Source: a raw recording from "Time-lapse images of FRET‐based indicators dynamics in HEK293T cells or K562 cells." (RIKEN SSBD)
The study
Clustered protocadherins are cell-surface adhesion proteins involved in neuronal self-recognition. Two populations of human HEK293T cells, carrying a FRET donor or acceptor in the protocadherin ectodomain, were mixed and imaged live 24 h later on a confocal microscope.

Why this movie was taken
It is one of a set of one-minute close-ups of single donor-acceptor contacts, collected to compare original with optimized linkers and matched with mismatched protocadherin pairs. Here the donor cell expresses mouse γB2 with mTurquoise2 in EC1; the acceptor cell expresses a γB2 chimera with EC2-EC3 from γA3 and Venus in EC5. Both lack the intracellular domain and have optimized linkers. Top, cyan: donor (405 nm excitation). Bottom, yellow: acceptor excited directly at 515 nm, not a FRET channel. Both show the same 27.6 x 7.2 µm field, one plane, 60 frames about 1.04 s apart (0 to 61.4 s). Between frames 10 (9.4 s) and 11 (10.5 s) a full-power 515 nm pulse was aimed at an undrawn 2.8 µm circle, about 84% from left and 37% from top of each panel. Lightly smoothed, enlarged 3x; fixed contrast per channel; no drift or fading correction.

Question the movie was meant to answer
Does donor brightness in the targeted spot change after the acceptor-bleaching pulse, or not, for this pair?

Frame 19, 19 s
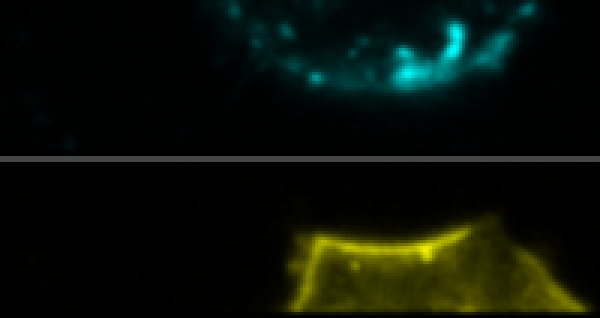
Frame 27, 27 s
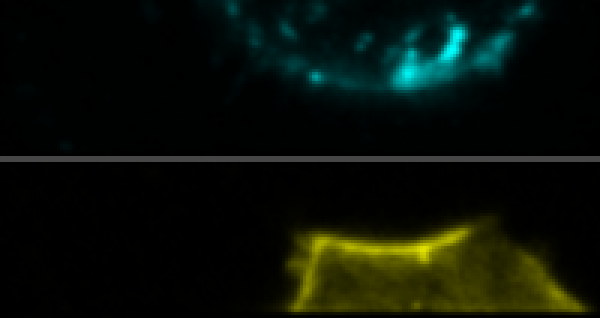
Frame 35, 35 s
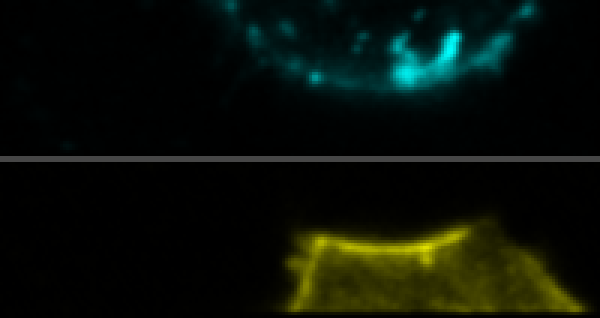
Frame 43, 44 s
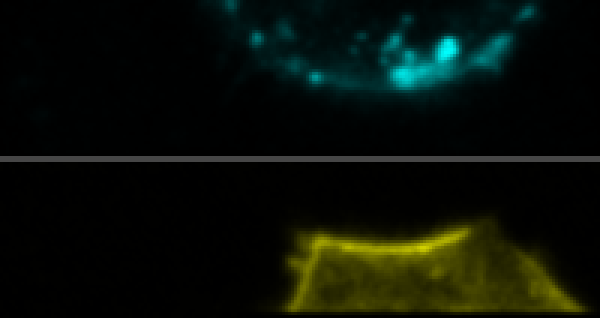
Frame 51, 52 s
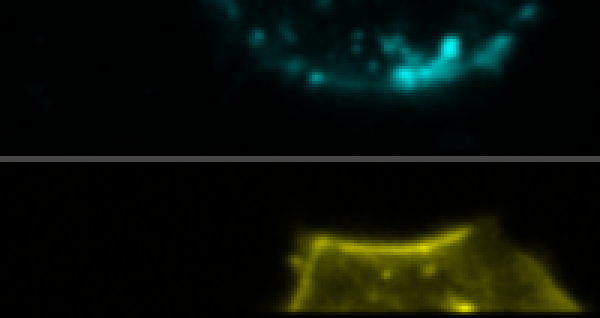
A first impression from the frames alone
The Venus stub lengthens before it seems to separate, and the spot later swings back under the same site. The stub is not static before release. It begins as a compact knob at 14-16 s and becomes a longer, thinner stalk by 36-40 s, roughly doubling its reach to under 1 µm. After the apparent break, the spot lies about half a micrometre toward the corner at 44-45 s, then is back directly under the old attachment at 47-50 s at a similar depth. A faint bridge to the membrane is suggested at 50 s, and the spot looks stretched toward the membrane at 54-55 s. This fits a slowly drawn-out tubule whose tip stays tethered by a thin neck better than a vesicle that undocks and leaves. A true scission followed by capture in the cortical actin remains possible. The detached spot shows no visible donor signal, so donor uptake here is not supported.

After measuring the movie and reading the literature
The "stub" is probably a vesicle near membrane
In one movie, what looked like a membrane stub being drawn out and pinched off is best explained as one compact fluorescent dot that came from inside the cell, lay against the membrane for about 27 seconds, and then moved roughly half a micrometre back in.

The first reader saw a Venus stub grow from the contact membrane, thin into a stalk, seem to break and leave a tip that swung back, and proposed a tubule drawn out on a thin neck. I find one event, in 1 of 6 movies, better explained by a vesicle. Two things limit that. During closest contact, frames 14-32, a short neck cannot be tested, because the answer changes with the knob-free frames used for subtraction. And the spot is mildly elongated across the membrane direction at frames 33-40, as much as a moderate tube would make it.

The beginning argues most strongly against a stub. At frames 11 and 12 there is no knob; at frame 13 a dim spot lies 0.73 µm from the membrane ridge; at frame 14 it is beside the membrane, and it slides 0.57 µm along it by frame 18. An outgrowth would start at the membrane.

Over all 27 frames beside the membrane its length shows no trend (rho -0.07) and its brightness none (rho -0.001), while its centre moves inward, 0.37 to 0.86 µm from the ridge, then about 1 µm. A round spot of fixed size put at the measured positions is enough to reproduce the apparent reach (r=0.96). Reach rises at most 1.5-fold, not twofold. Blur therefore suffices to make a stalk where spot and membrane overlap.

A one-sided stalk was then sought with a synthetic tube as positive control. None appeared at frames 33-40 or 46-60. Elongation without a one-sided excess suits a slightly oblong endosome, but that is inference. A 10-20 nm neck would escape notice throughout.

The break at frames 41-43 is dimming and broadening at nearly the same place, with one empty frame; leaving focus is the likely cause, and sameness of the object afterwards is inferred. Donor signal near the spot matches its surroundings during contact.

In the 5 other movies opened, no arrive-and-leave event was confirmed, although a detector recovered 18 of 18 inserted spots; the four late tracks inspected were moving edges. One movie had a stationary knob from its first frame. Nothing can be said about frequency, the bleaching pulse, mismatch or mechanism.

The source paper (PMC8593154) measured the bleached circle and does not mention this in the parts read. Docking then undocking is described for CD63 compartments (PMC11605659), so nothing new of substance remains. Fast z-stacks, pH quenching and an endosome marker would settle what the spot is and whether it ever opens.

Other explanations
(1) Slowly drawn-out tubule with tethered tip (first reader). For: elongation along the normal at f33-40 of the size a 30-unit tube would give, the reference-dependent excess at f23-32, and return to nearly the same site. Against: spot seen inside before contact; no lengthening with time; no one-sided signal at f33-60. By inference, a 50 nm tube with membrane-like Venus density should give about 30 units; a 10-20 nm neck would be missed. About 8%.
(2) Small elongated endosome or short tubular carrier lying beside the membrane: a variant of the preferred reading that explains the mild elongation; counted within it.
(3) Transient pore or kiss-and-run. For: long rest. Against: no measured Venus loss; no pH test. About 6%.
(4) Endocytosis in place with scission. Against: first seen 0.73 µm from the ridge at f13, full brightness by f14-15. About 3%.
(5) Fold or ruffle crossing the single plane. Against: it moves about 1 µm inside and stays. About 5%.
(6) Two different objects before and after f42: about 10% as a separate question of identity; would not rescue the tubule.
(7) Pulse response: arrival 2-3 s after the pulse, n=1, outside the circle; cannot be judged.

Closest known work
Nearest, opened: PMC11605659 (targeted passages). CD63 compartments in beta cells by TIRF are classed as docking, undocking, docking-and-undocking (appear, stay docked at least ~6 s, then leave in XY or Z; n=21) and visiting. Same: arrive, stay, leave. Different: TIRF, beta cells, CD63 label. Left as new: only that one Venus-protocadherin spot in a HEK293T cell appears to do likewise, which adds no principle.
PMC9988257 (opened, passages): resident, visitor and passenger insulin granules; fusion events in secretory cells.
PMC4217495 (opened, passages): receptor vesicles remaining at the membrane and reopening; pH reporters show fusion, absent here.
PMC4660814 (opened, passages): γA3 protocadherin in multivesicular bodies and tubules depending on a cytoplasmic motif; intracellular organelles, and the present constructs lack that domain.
PMC8593154 (opened): source paper; event not mentioned in parts read.
PMC6277416 (opened, no matching passage): exocyst tethering, abstract only. PMC3216661 not available.

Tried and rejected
Failed or weak tests: first script (import error); first neck statistic rejected because the membrane itself is uneven (37, 28 and 8 units in three periods); first detector missed even the main event and was corrected. In a check the main track starts at f12, one frame before the spot, through linking a weak membrane residual (about 8 units); tracks in other movies include moving edges, so raw counts are not event counts. Elongation was measured to challenge my own reading and partly went against it.
Data handling: frames are Gaussian-smoothed and enlarged 3x with fixed contrast; I sampled them back to one value per raw pixel (blocks identical). Smoothing and blur can create a false stalk where spot and membrane overlap, and that is the argument here. One plane cannot separate z motion from disappearance. Display clips at 255 in f15-18. Fading (membrane 119 to 105, f11-60) and ridge shift of about 0.05-0.07 µm are too small to make the motion, though the shift does affect subtraction. No projection or frame averaging is known; no repeated frame was seen, but none was formally tested for.

